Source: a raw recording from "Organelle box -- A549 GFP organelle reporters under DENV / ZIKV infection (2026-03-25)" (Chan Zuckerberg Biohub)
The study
Live human A549 lung adenocarcinoma cells, each well carrying one GFP-tagged organelle marker (NPM1, H2BC21, ACTB, SLC3A2 or G3BP1), were imaged in 3D every 6 h on a spinning-disk confocal, either uninfected (two wells), with dengue virus or with Zika virus.

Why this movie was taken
It is one field of many in a systematic collection following organelles and cell form over time under infection; nobody chose it for what it shows. It comes from Zika well D2 (9 fields with this marker, which may overlap and are not independent replicates). Left: GFP-tagged H2BC21, marking chromatin, as a maximum projection that may not span the full cell depth; reduced in size, gamma 0.7, fixed contrast, brightest parts may saturate. Right: label-free phase reconstructed from brightfield, one plane. Scale 0.353 µm per pixel. Only 4 frames, at 0, 6, 12 and 18 h after the first; filming began a few hours after virus was added, exact delay and dose not given. No channel reports which cells are infected. Cells can move, divide or detach unseen between frames. No bleaching, drift or focus correction was added.

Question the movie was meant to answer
Do the chromatin, nuclear shape, cell number or cell form change over 18 h in a Zika-exposed well, and if so how do they compare with uninfected and dengue wells?

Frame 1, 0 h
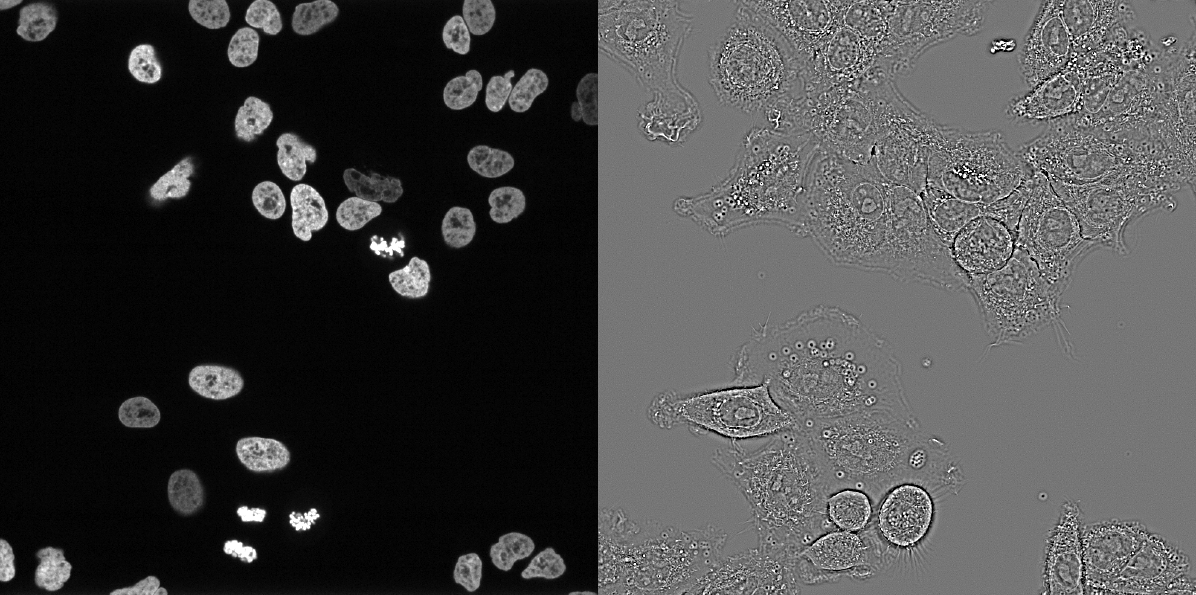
A549 cells are flat epithelial tumour cells that divide about once a day. Their GFP-tagged H2B is built into nucleosomes, so it reports where DNA is and how tightly it is packed, while nucleoli, poor in chromatin, appear as dark holes. Zika replicates in the cytoplasm on remodelled ER membranes, although its NS5 protein collects in the nucleus (PMC8699624), so most effects on chromatin would be indirect, through stress, innate signalling, cell-cycle disturbance or death. The series asks whether such effects emerge over 18 h; without an infection reporter, no cell here can be called infected.

At this point the population is mostly healthy and proliferating. About thirty-five interphase nuclei have finely textured chromatin and clear nucleoli, and their cells spread in adherent islands with open substrate between them. Division is under way: two rounded cells hold compact, irregular chromosome masses, probably prometaphase or metaphase, and two neighbouring cells each carry a small dense plate, probably sisters in late anaphase or telophase.

Several nuclei are notched or lobed, common in this cancer line. One dim, crumpled nucleus has chromatin pushed around large holes, and a dense cluster of granules lies against its dented edge, so cytoplasmic bodies may be pressing into it; damage is the alternative. A broad cell in the lower island contains many round inclusions, vacuoles or lipid droplets; Zika can cause vacuolation in other cells (PMC9555206), but so can ordinary stress.

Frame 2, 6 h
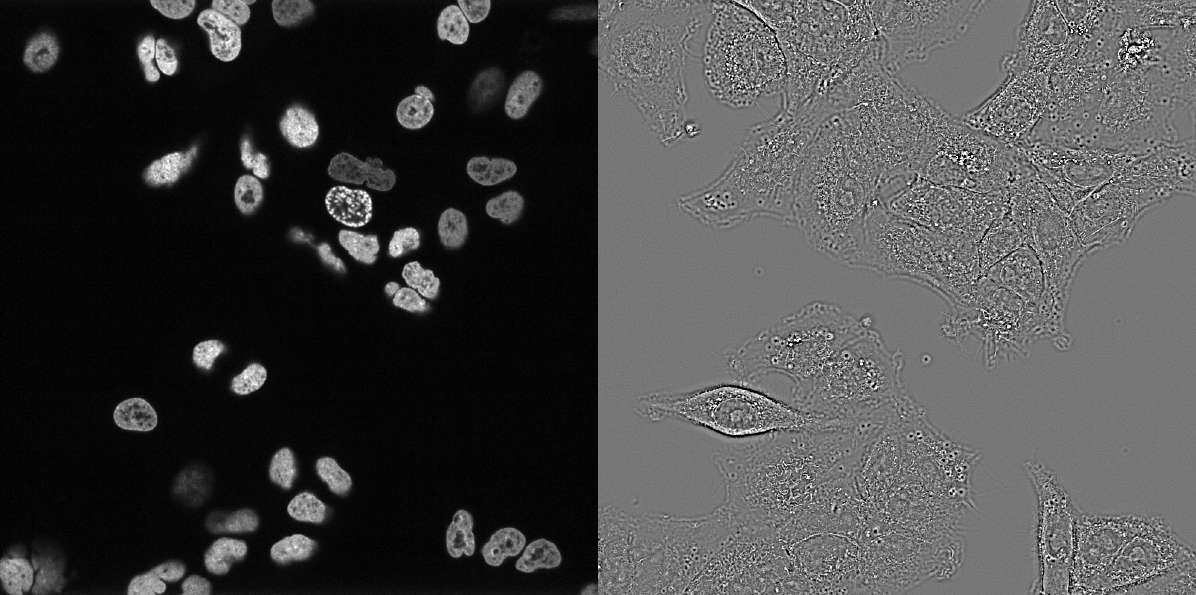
The population kept dividing through these 6 h. Every mitotic cell from the first frame has gone from its rounded, condensed state, the lower island now holds more interphase nuclei, and the nuclear count in the field rises from the high thirties to the mid-forties, partly perhaps by movement across the edges. The broad, inclusion-filled cell probably divided as well: two smaller nuclei replace its one, in neighbouring cells that both carry inclusions, so that vacuolation did not block the cell cycle.

One central nucleus has packed its chromatin into bright clumps along a smooth, intact rim, most likely prophase, though early death or stress condensation is possible.

Nuclear edges are softer across the whole field, as also in the uninfected and dengue fields at this time, so the focal depth changed and odd outlines here are weak evidence of damage. One nucleus has a small chromatin body beside it, either a micronucleus or a lobe whose connection lies outside the imaged depth. Two blurred masses share a thin strand, perhaps a bridge from faulty segregation or one stretched nucleus. Neither needs to reflect Zika. The dim, crumpled nucleus persists, still dented beside its granule cluster but with fewer holes, which weakens the case that it is damaged beyond survival.

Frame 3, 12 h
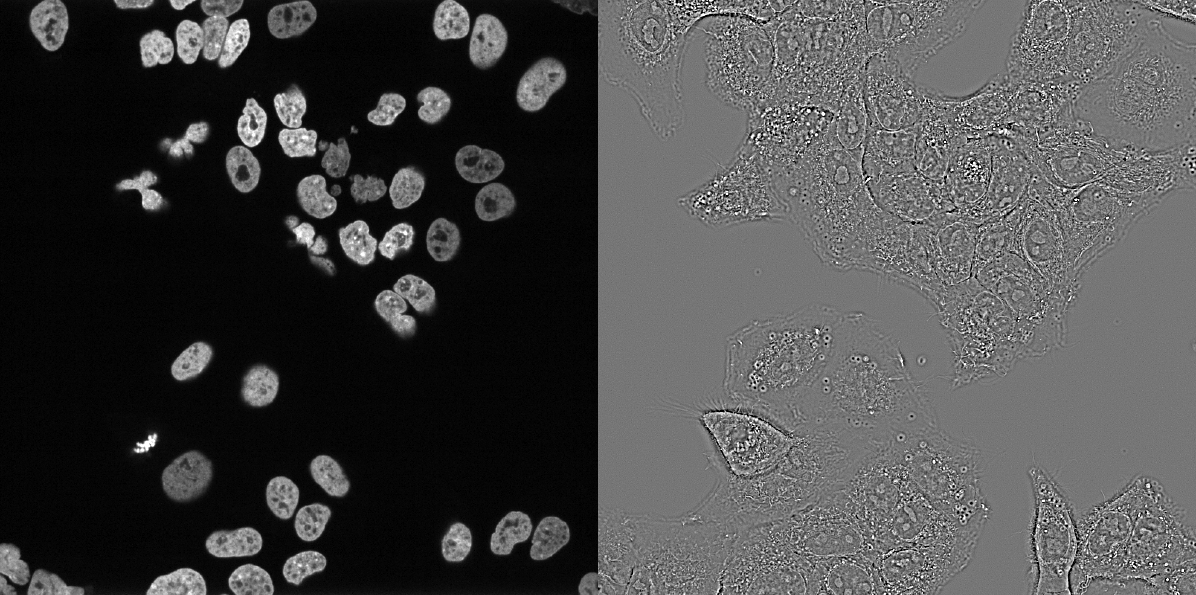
The population is still cycling, but some divisions now seem to leave badly shaped nuclei. The spindle-shaped cell beside the lower island has entered mitosis: its interphase nucleus is now a small, dense chromosome mass, and the cell has contracted, leaving fine retraction fibres. The clumped nucleus has gone without a shrunken remnant, favouring prophase over death, though its daughters cannot be traced.

The dim, crumpled nucleus has been replaced by two equally dim, ragged nuclei with small chromatin bodies nearby. It probably divided, perhaps with lagging chromosomes that formed micronuclei; fragmentation of one nucleus is less likely. At the upper island's edge, two multilobed nuclei lie where one tailed nucleus was, each in a granule-packed cell. The single cell there already held dense granules at 0 h, so it probably divided and its daughters kept them. The thread-linked pair is now a cluster of lobes in sharp focus, so its odd shape was not only blur. Faulty segregation, nuclear reassembly or pressure from the granules could explain these shapes.

The inclusion-bearing cells have larger, rounder nuclei, as expected for growing daughters, though part of the gain reflects restored focus. The nuclear count rises only slightly, to about fifty, and widespread death is absent. Zika raises lagging chromosomes and micronuclei in neural progenitors (PMC5180086), but an uninfected field of this collection also shows a crumpled nucleus giving way to a mitotic plate and then two ragged nuclei, so the virus is not required.

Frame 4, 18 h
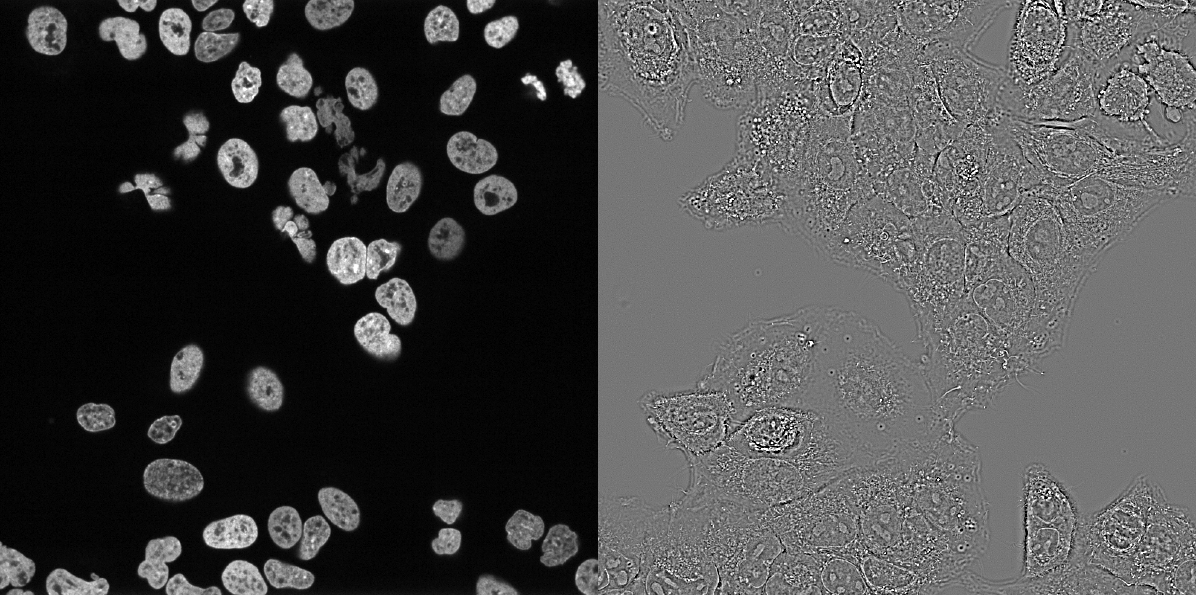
The cells are still dividing and growing at 18 h, but the misshapen nuclei are not recovering. The mitotic cell beside the lower island has been replaced by two small interphase nuclei, probably its daughters, and the spindle-shaped cell at the lower right now holds two small nuclei where it had one. In the upper right, a broad cell with a large nucleus has given way to two rounded, blebbing cells with condensed chromatin. These are probably sisters late in division, when the cortex often blebs, although early apoptosis is possible.

The dim, ragged pair has become more folded without condensing, so these cells are not in obvious apoptosis. One of the two now curves as a crescent around a cluster of granules, which suggests that cytoplasmic bodies are pressing into it. The lobed nuclei at the island's left edge, in cells packed with granules, have kept their lobes for 6 h, which makes my earlier idea of transient reassembly less likely. Lasting segregation damage would fit, as would deformation by crowded cytoplasm. In other work, Zika gathers the ER into a compact body that bends the neighbouring nucleus into a bean shape by 24 h (PMC8699624). Infection is unmarked here, however, and uninfected fields also contain ragged and lobed nuclei at this time.

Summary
A549 cells divide while attached to the substrate. They round up, condense their chromatin, segregate it, then respread and rebuild nuclei. H2B-GFP follows the chromatin through this cycle. Zika replicates on cytoplasmic ER membranes, so most nuclear effects would probably be indirect, although its NS5 protein enters the nucleus (PMC8699624).

At 0 h most cells were in interphase, several were in mitosis, and one nucleus was already dim and crumpled beside a cluster of granules. By 6 h the mitotic cells had been replaced by interphase nuclei, and the inclusion-filled cell had probably divided. At 12 h a spindle-shaped cell was in mitosis; two small nuclei stood in its place at 18 h, when another probable late division appeared in the upper right. The islands filled in as cells were added.

A minority of nuclei became misshapen. Two dim, ragged nuclei replaced the crumpled one by 12 h and were more folded at 18 h, while lobed nuclei at the upper island's left edge kept their lobes from 12 to 18 h. Faulty segregation and deformation by the cytoplasm both remain possible.

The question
The movie answers this partly: it describes this field but cannot isolate the effect of Zika. Cell number rose, from about 39 chromatin bodies at 0 h to about 55 at 18 h, with uncertainty from lobed nuclei and movement across the edges. Most nuclei kept normal texture and nucleoli. Irregular nuclei became more conspicuous at 12 and 18 h, but notched ones were present at 0 h. Outlines at 6 h are less reliable because nuclear edges softened then in every well examined. Most cells stayed spread and attached, without widespread rounding or loss.

A spot check of other fields gives a tentative comparison. Automated object counts rose about 1.6-fold here, 1.6 to 1.9-fold in three uninfected fields, and 1.8-fold in one dengue and one further Zika field, so proliferation was not clearly blocked. Strongly indented nuclear outlines at 18 h numbered about 5 of 44 here, 13 of 64 in the second Zika field, 5 of 58 in dengue and 5 of 101 in the uninfected fields together. That hints at more deformed nuclei after Zika, but the counts are small, the Zika fields share one well and are more crowded, and touching or blurred nuclei add error. Infection is unmarked, filming began after virus was added, and 6 h gaps hide most individual divisions.

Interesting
First, the lobed nuclei at the upper island's left edge lie in granule-packed cells, and the cell in that place was already granule-rich at 0 h. Crowded organelles or a virus-remodelled ER might be indenting them, or segregation may have failed. The persistent shape is clear; the cause is a guess. Staining for viral envelope protein or dsRNA, ER and lamin, compared with uninfected wells, would separate these.

Second, the dim nucleus apparently gave rise to two ragged nuclei that stayed dim and uncondensed for 6 h, one of them curving around granules. An uninfected field shows a similar sequence, a crumpled nucleus, then a mitotic plate, then two ragged nuclei, so this can happen without virus. I am moderately sure of the descent. Imaging every few minutes, with a DNA dye and staining for lamin and cGAS, would test division against fragmentation and show ruptured envelopes.

Third, the two probable daughters of the inclusion-filled cell differ from 12 h: one keeps more inclusions and stays granular while the other looks flatter and clearer. Inclusions may have been inherited unequally or cleared at different rates. My confidence is low from one phase plane; 3D tracking with lipid-droplet and lysosome dyes would test it.

